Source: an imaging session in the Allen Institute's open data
# Inhibitory cells that prefer an empty screen: visual cortex in a mouse that ran and ignored its task

For an hour this mouse was offered water for noticing when a flashing picture changed. She answered 10 of 316 changes and spent most of the hour running. The inhibitory neurons of her primary visual cortex registered the changes anyway. But the strongest sustained activity in the upper layers came when the pictures stopped and the screen stayed grey.

More than half of the recorded cells became more active when a flash was left out. Such activity is often read as a sign of violated expectation. Here it looks mainly like the first second of a state that can last five minutes: these cells are active on an empty screen, and pictures keep interrupting them. A smaller and deeper population does the reverse. Running lifts both. And once, for about 40 seconds, the population's average activity sank to its lowest level of the day while the mouse mostly kept running.

## The circuit and the experiment

Cortical inhibition comes from several families of cells. Other work has shown that parvalbumin (PV) cells mostly inhibit the cell bodies of excitatory neurons, and somatostatin (SST) cells their dendrites. Cells containing vasoactive intestinal peptide (VIP) are common in the upper layers and inhibit SST cells, which inhibit them in return. Layer 1 has its own inhibitory types, including neurogliaform cells. Which family is active therefore sets where inhibition lands on the excitatory cells.

This adult female mouse carried the calcium indicator jGCaMP8s in inhibitory neurons of all families. The recording does not say which cell belongs to which, so every assignment below is a guess. A two-photon microscope sampled eight planes, from 36 to 298 µm deep, about 11 times a second, in a column 400 µm wide. It yielded 478 cell bodies, counting only once the 36 that appeared in two planes. Activity is given as fluorescence in percent above a cell's baseline, and differences in percentage points.

One of eight natural pictures flashed for 250 ms every 750 ms, with grey in between. It repeated, typically about ten times, and then changed. About 4% of flashes were omitted. Five minutes of grey came before and after the task, and ten showings of a 30-second film ended the session. In this protocol the session is a later one with a second picture set, introduced after training on a first.

The mouse licked after 3% of changes and 2% of comparable repeats. She ran for 68% of the task, typically at 38 cm/s. The session thus shows an active animal's cortex with almost no reward or trained response mixed in.

## 1. A missing flash divides the cells, and the balance shifts with depth

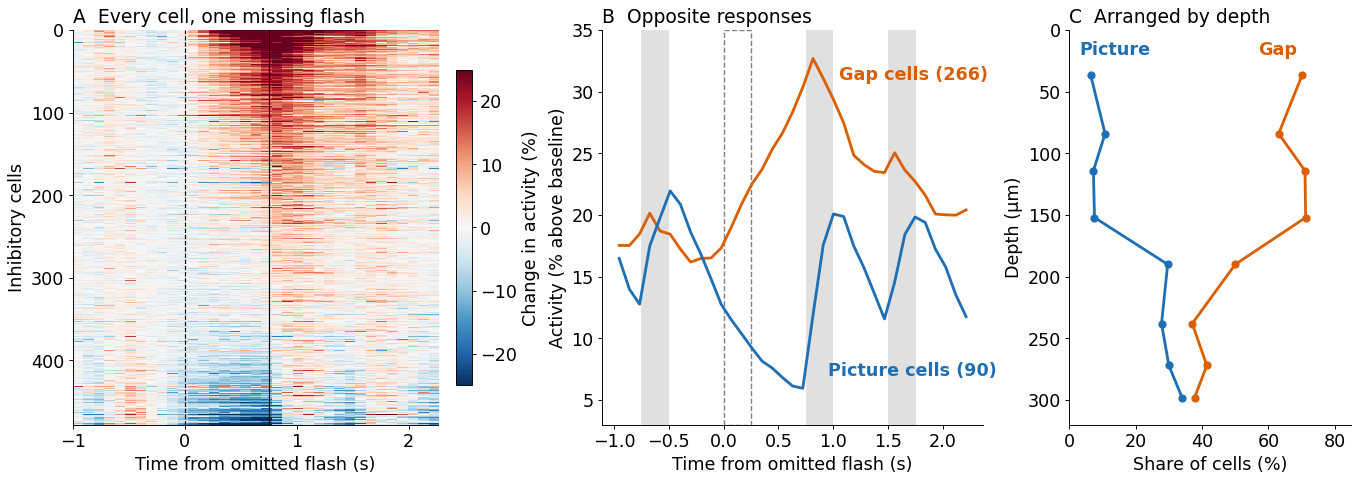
When a flash was omitted, 266 cells (56%) rose, by 12 points on average, and kept rising until the next picture arrived. I call them gap cells. Another 90 (19%) fell, by 8.5 points. I call them picture cells, since 85 of them were excited by ordinary flashes. The remaining 122 did neither reliably. In the figure, shaded bars are flashes and the dashed outline is the missing one.

The two groups are the ends of a continuum, but a cell's place on it was very stable. Responses to alternate omissions correlated at 0.96 across cells, and the gap cells as a group rose on 92% of 188 omissions.

Down to 152 µm, 69% of cells were gap cells and only 8% were picture cells. From 190 µm downwards the shares were 42% and 30%. The difference held among equally noisy cells. The step lies within layer 2/3, but also just where the microscope's two beams divide the planes, so its sharpness is uncertain. Layer 1 sided with the upper group: 33 of the 47 cells at 36 µm were gap cells.

The rise did not depend on the mouse speeding up, since it was still 9 points when her speed held steady. Nor was it glow from the surrounding axons and dendrites, which brightened about a third as much, and equally around both groups. The picture cells' fall is partly hidden by that glow: only 36 cells show it reliably before the glow is subtracted.

VIP cells are known to ramp up during omissions of familiar pictures, and to be driven by the pictures themselves when these are novel (Garrett and colleagues, eLife 2020). By that standard this cortex treated its second picture set as familiar. Many gap cells are probably VIP cells, and the picture cells probably PV and SST cells. But VIP cells are a minority of inhibitory neurons, especially in layer 1. A share near 70% suggests that other superficial types behave the same way.

## 2. The omission response is the start of a state that lasts minutes

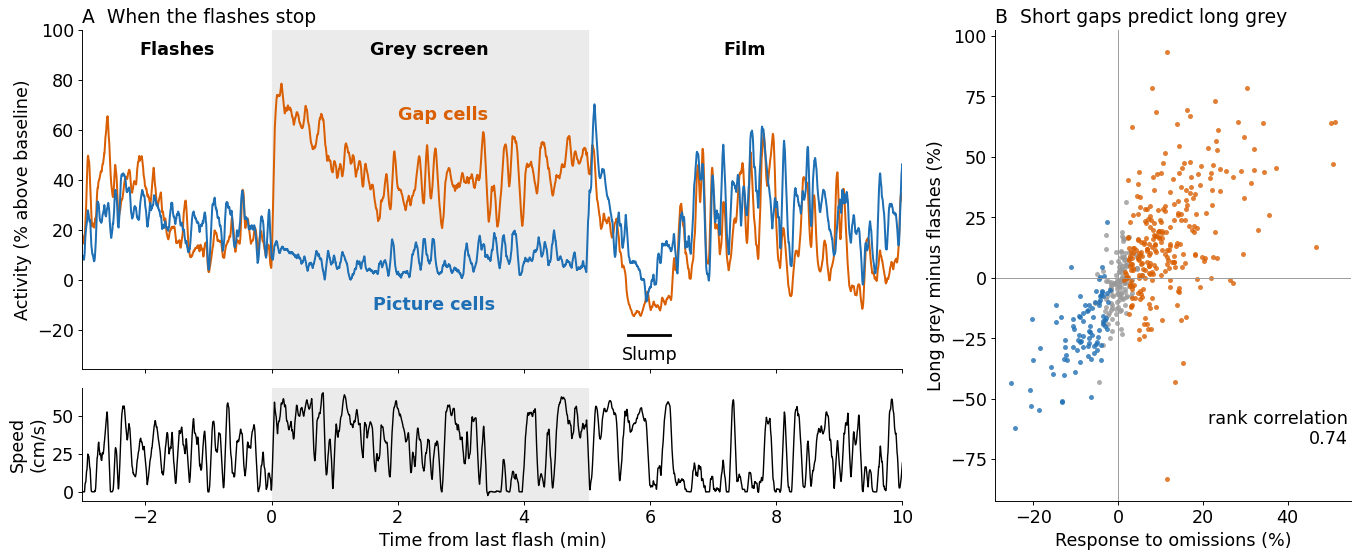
The end of the task was in effect an omission that never ended. During an ordinary omission, gap cells reached 32% before the next picture cut them off. After the last flash they climbed to 75% within ten seconds, above any ten-second stretch of the task. They sagged over the next minute or so and then held, averaging 41% through the last three minutes of grey. Picture cells stayed low until the film began.

The mouse broke into a run as the flashes ended, which probably inflated the first peak. Running does not explain the plateau. At matched speeds of 30 to 55 cm/s, gap cells averaged 47% on grey against 30% in the last ten minutes of the task. Picture cells averaged 7% against 29%. In the mouse's brief pauses, gap cells averaged 34% against 12%.

A cell's response to brief omissions predicted its shift over those five minutes, with a rank correlation of 0.74. The relation held within every plane (0.60 to 0.82). Slow drift is an unlikely cause, because arbitrary stretches of the task gave at most 0.41.

The same ordering was present on the grey screen before the task (0.67), when no flash had yet been shown that day. Measured against one fixed baseline, gap cells stood about 15 points higher on grey than during the neighbouring flashes, both before the task and after it. The state is therefore no rebound from an hour of pictures.

Timing points the same way. Firing inferred from the calcium signal began to rise about a quarter of a second before the flash was due, when an omission could not yet be detected. It roughly tripled and then levelled off about 0.2 seconds after the due time. Electrical recordings in this task have likewise found ramps that pass uninterrupted through the missing flash (Science Advances 2025, PMC12094227). A contribution from learned timing is not excluded.

The probable mechanism is release from inhibition. On this view each picture recruits picture cells, these hold the gap cells down, and the hold wears off on grey. That would fit the opposite contrast preferences and mutual antagonism of VIP and SST cells (Millman and colleagues, eLife 2020), though no connection was measured here.

## 3. For 40 seconds, the population slumped while the mouse ran

The film first drove the picture cells hard. Then, from about 40 to 80 seconds after it began, mean activity across all cells fell to 6% below baseline. It averaged 20% above baseline in the rest of the film, and no earlier 40-second stretch had fallen below +5%. Of the 478 cells, 464 were lower during the slump than afterwards. Yet the mouse ran for 82% of it, at a mean of 35 cm/s, which normally raised most of these cells.

The scenes alone were not responsible, because later showings brought only dips of a few seconds. The cortex was also still seeing: the population's fast, film-locked pattern was as reliable as on other showings.

Part of the fall may be optical. Even the steadiest cells dimmed by 19%, and widening blood vessels can darken two-photon signals (eLife 2025, PMC12119086). But uniform dimming would shrink all fluctuations alike. Instead, the slow fluctuations of gap cells collapsed to 29% of their later size, while those of picture cells kept 68%. The gap cells, at least, seem to have gone nearly silent.

My guess is that five minutes of high activity left the gap cells adapted, so that continuous visual input shut them down unusually completely. That would not explain the fall in picture cells, which had been quiet on grey; a passing loss of neuromodulatory drive could cover both. This was a single event, noticed after the fact. It suggests that running alone does not guarantee an active inhibitory population.

## 4. The cells signalled changes that the mouse did not report

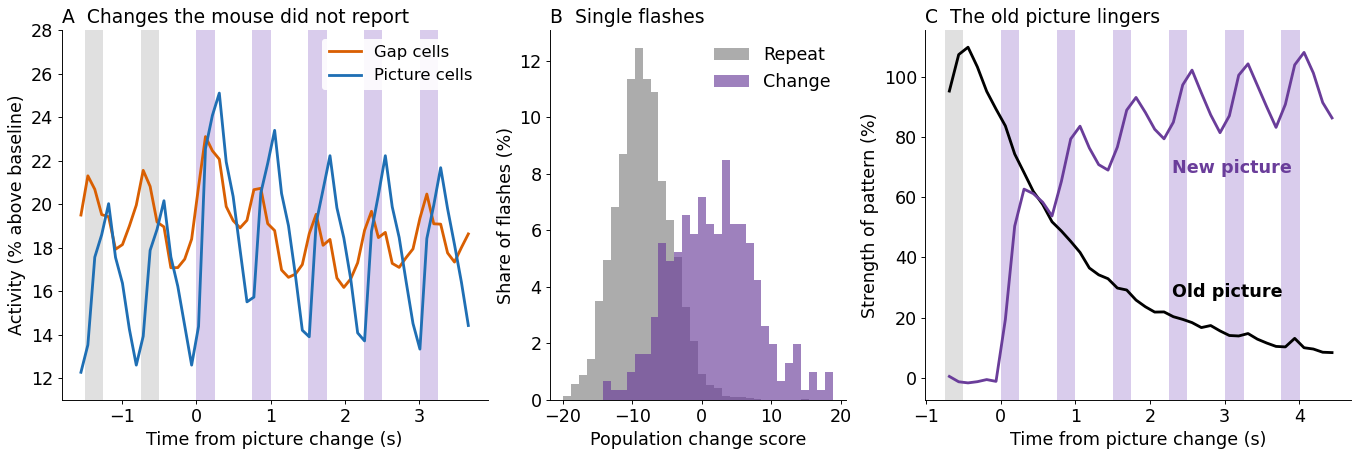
A repeated picture raised the average cell by 1.9 points. A changed picture, shaded purple in the figure, raised it by 5.5, or 2.9 times as much. The response was significantly larger in 331 cells (69%) and smaller in only 10. Four fifths of the extra response survived full subtraction of the surrounding glow. The enhancement cut across both groups, and its size in a cell was unrelated to that cell's omission response (correlation −0.06).

Single flashes carried the signal. A weighted sum of the cells, tested on held-out parts of the session, caught 61% of 306 unreported changes while mistaking 2% of repeats for changes. The mouse, at a similar false-alarm rate, caught 3% of all changes. On a scale where 0.5 is chance and 1 is perfect, the cells separated changes from repeats at 0.92. They reached 0.84 within about the first 130 ms, and 0.88 when the mouse stood still. Running speed alone gave 0.62, and shuffled labels 0.51.

The mouse was not wholly oblivious. When running fast, she briefly slowed by 8.1 cm/s after an unreported change, against 4.5 cm/s after a repeat. Her failure to lick probably reflects motivation more than vision.

The likely mechanism is adaptation specific to each picture: repeats use weakened excitatory inputs, and a new picture arrives through fresh ones.

## 5. Adaptation comes and goes quickly, but the old picture lingers in the calcium signal

One presentation was enough to remove the extra response. The second flash of a new picture raised cells by 1.6 points, and later flashes by about 2. The response to a change did not grow with the number of repeats before it (correlation −0.03), though nearly all changes followed nine or more flashes.

One missing flash restored much of the response. When the same picture returned after an omission, picture cells, starting from a lower level, jumped more than twice as far as usual, about as far as for a change. Their inferred firing was 40% above that on a repeat, against 60% for a change. Much of their adaptation thus seems to lift within a pause of 1.25 seconds.

The pattern of activity across cells identified which of the eight pictures was showing on 98% of repeats, but on at most about half of change flashes. The old picture's pattern was still there, fading with a time constant of about 1.4 seconds. The fresh rise at a change, taken alone, identified the new picture nearly 80% of the time.

The lingering pattern looks like a memory that could serve to compare pictures, but one result argues against that. After 0.7 seconds, 52% of it remained if a new picture had appeared, and 54% if the flash had been omitted. A trace so indifferent to new input is most simply explained by slow clearance of calcium from the cell bodies. Lingering fluorescence in these cells need not mean lingering firing.

## 6. Movement is announced early and multiplies the picture response

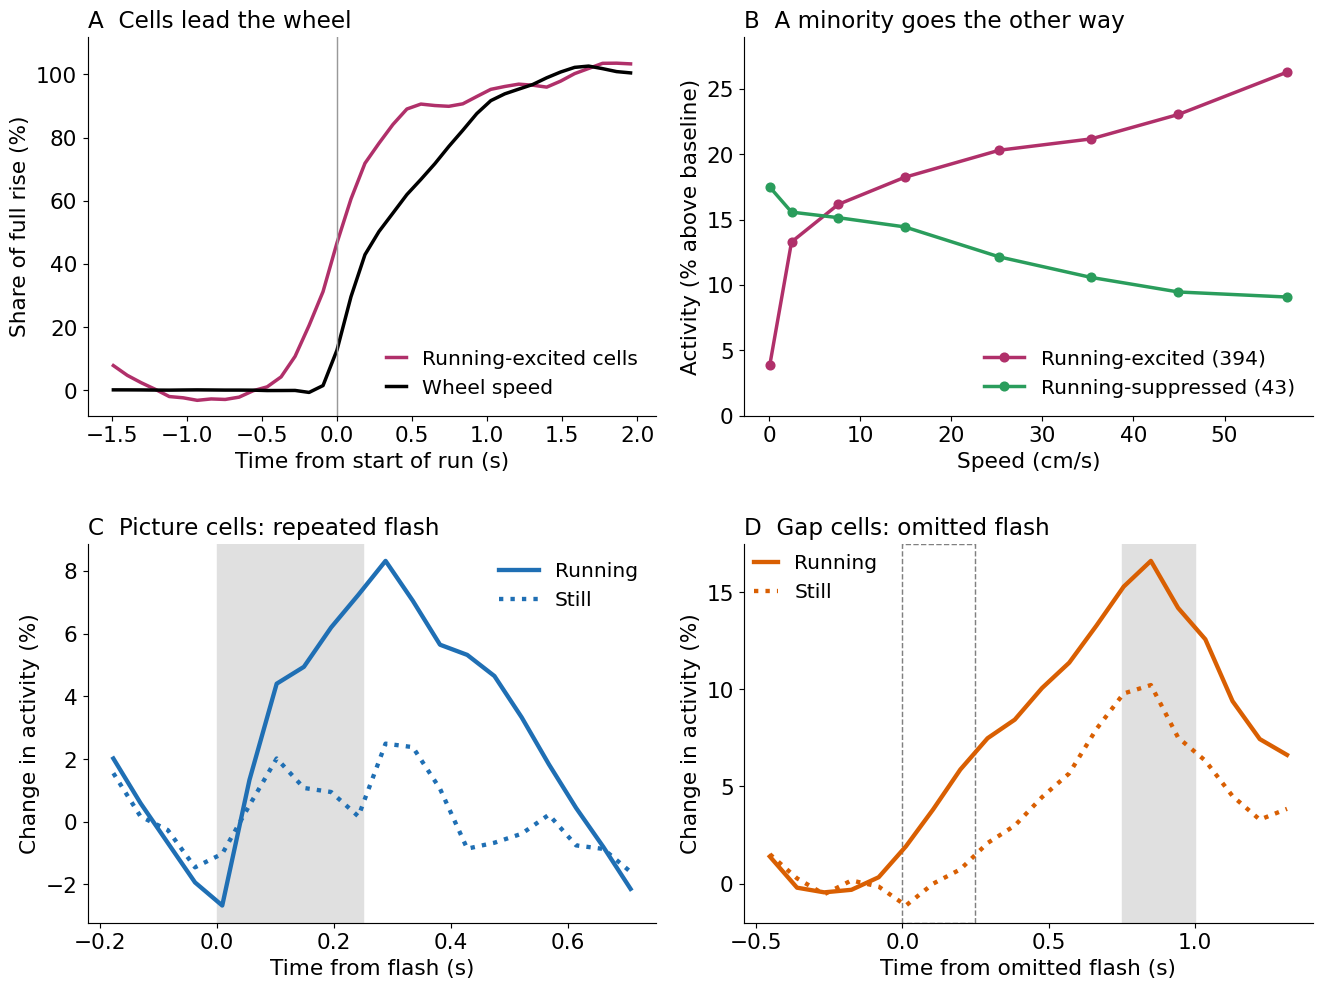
Running raised the activity of 394 cells (82%), gap cells and picture cells alike. Across 171 starts from rest, these cells began to rise about 0.3 seconds before the wheel turned. They had completed about a third of their rise when it began to move. A lead of this size is hard to explain by shaking from the run itself, although small postural movements could come first.

Activity climbed most steeply at low speeds. These cells averaged 4% at rest, 13% below 5 cm/s, and 26% above 50 cm/s. Most of those slow moments, however, lay within a second of a faster run, when activity was already rising or still fading. An isolated shuffle gave about a quarter of the effect of a sprint.

Running also changed what a picture did. The picture cells' response to a repeated flash grew from 1.8 to 6.1 points, a factor of 3.4 (95% interval 2.6 to 4.8), and it grew in 87 of the 90 cells. The gap cells' omission response grew less, from 8.5 to 12.5 points, a factor of 1.5 (0.9 to 2.8). That estimate rests on only 19 omissions at rest. Still, standing largely muted the response to a picture and left much of the response to its absence.

A simple account in which running excites VIP cells and so silences other inhibitory cells does not fit this joint rise. Others have also found that running raises VIP, SST and PV activity together during visual stimulation (Pakan and colleagues, eLife 2016). The sustained drive could come from cholinergic axons, which signal locomotion to visual cortex in a nearly on-or-off way (eLife 2024, PMC11281783). In that study, though, they lagged the start of a run by about half a second, so the early rise may have another source. Without a pupil measurement, movement and arousal cannot be separated here.

## 7. A superficial minority prefers a stationary mouse

Forty-three cells (9%) went the other way, falling from 17% at rest to 9% at top speed. They made up 15% of cells down to 114 µm and 5% of those below. They fluctuated together, with a median correlation of 0.21 among themselves and 0.06 with the running-excited cells. Most (84%) kept their negative relation to running on the final grey screen, so it did not depend on the pictures. They rose briefly as a run began and sank only over the next second or two, which argues against a simple jolt out of focus.

Forty-three may be an overcount, because the surrounding tissue brightens with running and removing its glow can overcorrect. Twenty-four of the cells stayed negative with no correction at all, about half of them reliably. Particular molecular subtypes, including one kind of VIP cell, are known to prefer stationary states (Bugeon and colleagues, Nature 2022). These cells may be such a subtype, supplying inhibition to the upper layers when most of their neighbours withdraw.

## 8. Activity is dense, and almost no cell is indifferent

Two thirds of the cells (320) distinguished among the pictures once running was accounted for, including 96% of picture cells. They did so by degree: 59 of the 90 picture cells were excited by at least seven of the eight pictures. On a sparseness scale from 0 (equal responses to all pictures) to 1 (a response to only one), the median was 0.28 among the 314 cells that rose at flashes, many gap cells included. Only ten exceeded 0.7. Such breadth is expected if inhibitory cells pool input from many differently tuned excitatory neighbours.

Large calcium events, those standing at least three times above the noise, came about 3.5 times a minute in the median cell. They were typically 57 points high and 1.6 seconds wide, so they are probably episodes of raised firing and not single spikes. One shared fluctuation, tied to running, accounted for 24% of the variance across the population.

Fifty-two cells showed neither an average response to flashes nor a preference among pictures, but 39 of them were gap cells. Only nine cells ignored flashes, changes and omissions alike, and eight of those varied with running. Very faint or silent cells would have escaped detection. Among those that could be seen, a cell that seemed to respond to nothing shown was usually responding to the empty screen.

## What this session suggests

In this one mouse, three influences shaped inhibition in the upper cortex. Whether a picture was present decided the balance between a mostly superficial population and a mostly deeper one. A change of picture briefly lifted both. Movement raised both and amplified the visual drive. None of this required her to perform the task.

If the guessed identities are right, each flash shifts inhibition from cells that mainly target other inhibitory cells and the topmost dendrites to cells that restrain excitatory neurons more directly, and each gap shifts it back. Testing that will need the molecular identity of these cells and a record of the excitatory neurons they control.

